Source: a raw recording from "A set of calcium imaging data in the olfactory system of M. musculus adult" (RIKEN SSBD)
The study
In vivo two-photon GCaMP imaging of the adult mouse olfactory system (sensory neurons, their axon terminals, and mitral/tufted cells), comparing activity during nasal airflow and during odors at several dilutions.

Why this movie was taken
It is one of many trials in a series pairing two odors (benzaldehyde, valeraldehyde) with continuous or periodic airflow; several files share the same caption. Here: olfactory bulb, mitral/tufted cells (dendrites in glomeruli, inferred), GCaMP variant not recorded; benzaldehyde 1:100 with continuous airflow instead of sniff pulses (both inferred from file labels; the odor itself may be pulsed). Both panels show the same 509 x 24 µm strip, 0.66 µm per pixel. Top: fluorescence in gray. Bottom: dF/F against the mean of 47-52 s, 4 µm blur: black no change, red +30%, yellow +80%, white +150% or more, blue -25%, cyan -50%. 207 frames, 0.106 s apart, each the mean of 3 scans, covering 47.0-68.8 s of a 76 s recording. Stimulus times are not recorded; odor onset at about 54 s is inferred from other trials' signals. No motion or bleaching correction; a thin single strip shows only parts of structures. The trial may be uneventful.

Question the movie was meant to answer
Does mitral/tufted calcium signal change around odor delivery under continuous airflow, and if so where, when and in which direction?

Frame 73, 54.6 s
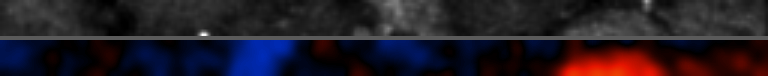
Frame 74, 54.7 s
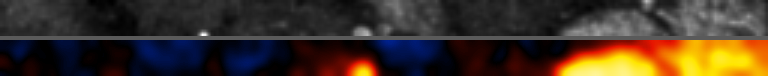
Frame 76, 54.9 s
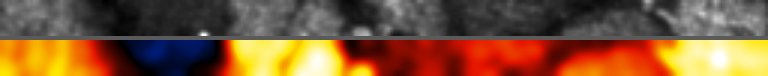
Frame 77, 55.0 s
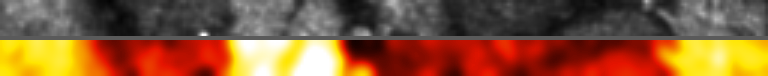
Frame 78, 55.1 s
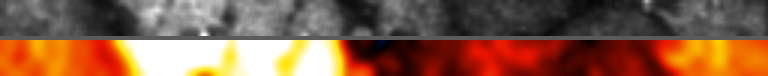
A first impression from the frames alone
Glomeruli hold fixed, spatially non-monotonic phases within a 0.6 s odor-linked cycle. Seen: after the dome, peaks come about 0.06 s later past its rim, 0.14 s in the compact profile, 0.2 s in the end domain, 0.35 s in the late region and 0.46 s in the 70 µm domain. The order holds over ten pulses. The 70 µm domain touches the dome yet lags it most, while the distant end domain follows early, so distance does not set the delay. Inference: receptor latency, local circuitry, or both assign each glomerulus a phase, which could carry odor identity even under steady airflow. The smallest lags are below the frame interval and rest on averaging across pulses.

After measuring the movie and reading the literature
Glomeruli fire in a repeatable order each pulse
In one strip of a mouse's smell centre, patches light up one after another in each 0.6-second cycle during benzaldehyde, with delays of up to about half a second that repeat almost exactly in a second trial and differ with another odor.

What could not be tested comes first: no movie shows sensory input, inhibition was not blocked, only one dilution and one field were available, and there is no stimulus trace. Cause and coding therefore remain open.

Mitral and tufted cells collect odor input in glomeruli, each fed by one receptor type, so the moment at which a glomerulus becomes active can differ between odors. In this trial six domains flash every 0.600 s during benzaldehyde, in the same order in 8 of 8 fitted pulses. After the dome come the right end domain (0.063 s), the compact profile (0.145), the left end (0.201), the late region (0.359) and the 70 µm domain (0.473), with spreads of 4-18 ms. Half-rise times give the same lags. A toy calculation limits waveform effects to about 0.2 s, which excludes them for the two latest domains and leaves the half-rise times as the argument for the others. Line scanning adds up to about 25 ms between rows, but lags from the same rows are nearly unchanged, and simulated frame averaging does not create them. Two weaker domains lock poorly.

The rhythm appears with odor: no column is locked before odor in the continuous-flow trials, whereas the same test finds about 60% locked in the periodic ones. Pulsed odor is the natural, inferred reading.

The second continuous benzaldehyde trial repeats the order in 8 of 8 pulses and the phase to 3 ms per column, although it starts 1.1 s later. Under periodic flow the full order holds in only 5 and 4 of 8 pulses, because compact and right end tie; the coarser order of four domains holds in 32 of 32 pulses over four benzaldehyde trials. With valeraldehyde the full order is seen in 0 of 16, the right end joins the dome, and three domains respond weakly.

'Fixed' is too strong. The late domains advance about 7 ms per pulse; on the first pulse compact and right end are not ordered, and the 70 µm domain starts 0.59 s after the dome, or 1.18 s under periodic flow. Bulbar inhibition or odor build-up could explain this; neither was examined.

Odor- and glomerulus-specific latency is established, nearest in PMC6597857, also; input timing resists blockers. The probable source, Iwata and colleagues 2017, names phase coding of odor identity in its title. I could not open it, so that match rests on title, label and memory. The observation is confirmed, and the idea is ordinary for this field.

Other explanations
(1) Waveform shape with equal onset. Against: half-rise equals peak lag; identical drive through very fast to very slow kernels spreads phase by at most 0.205 s, short of the late region and 70 µm domain. For: the left end (0.20 s) and shorter lags lie inside that toy range and rest on half-rise times alone. Under 10%.
(2) Line scan, frame averaging, motion, bleed-through. For: line scan really adds up to about 25 ms across the strip. Against: same-row lags nearly unchanged, simulated sampling recovers lags, 0-1 px motion, 3 ms repeat. Under 2% for the order; the 0.06 s lag also survives.
(3) Sensory-neuron latency alone. For: stable early domains, and literature that input dynamics dominate. Against: advancing late domains and the skipped cycle, not decisive. About 40%.
(4) Intrinsic rhythm or the animal's own breathing. Against: no pre-odor locking in continuous trials; same map when the response starts 1.1 s later. Under 5%.
(5) The 70 µm domain leads the next pulse by 0.13 s. Against: first-rise delay and persistence. About 10%.
(6) Airflow pulsed together with the odor valve in 'continuous' trials: cannot be tested without stimulus records.

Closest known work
Nearest opened: PMC6597857: two-photon mitral/tufted and OSN imaging with artificial inhalation; latencies glomerulus- and odor-specific, broader in mitral/tufted cells. Differs: slow single inhalations, not a 0.6 s train in steady flow. Left as new after it: only this train format and the 5-7 ms per pulse advance, probably within the source paper's scope.
Iwata et al. 2017 (no PMC copy found, not opened): title-level match, probably the same data.
PMC6397951 (opened): glomerulus-specific onset latencies over about 150 ms, juxtaglomerular cells.
PMC8059884 (opened): glomerulus- and odor-specific glutamate latencies onto mitral/tufted dendrites.
PMC8578712 (opened): GABA-B block, or block of postsynaptic excitation, leaves input dynamics unchanged.
PMC12236928 (opened): latency ranks of two glomeruli swap between methyl valerate and benzaldehyde.
PMC9145232 (search opening only): mitral/tufted cells follow odor pulses.

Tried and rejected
Rejected: waveform shape for the two latest domains; intrinsic rhythm; motion, line scan and frame averaging as source of the order; a smooth travelling wave; strict phase invariance; one order for all odors and airflows. First drift test failed during responses and was replaced. Domains at 235-335 px lock poorly (resultant length 0.69-0.94 in the main movie) and were left out, so 'all odor-driven domains' is too wide. Source paper not found.

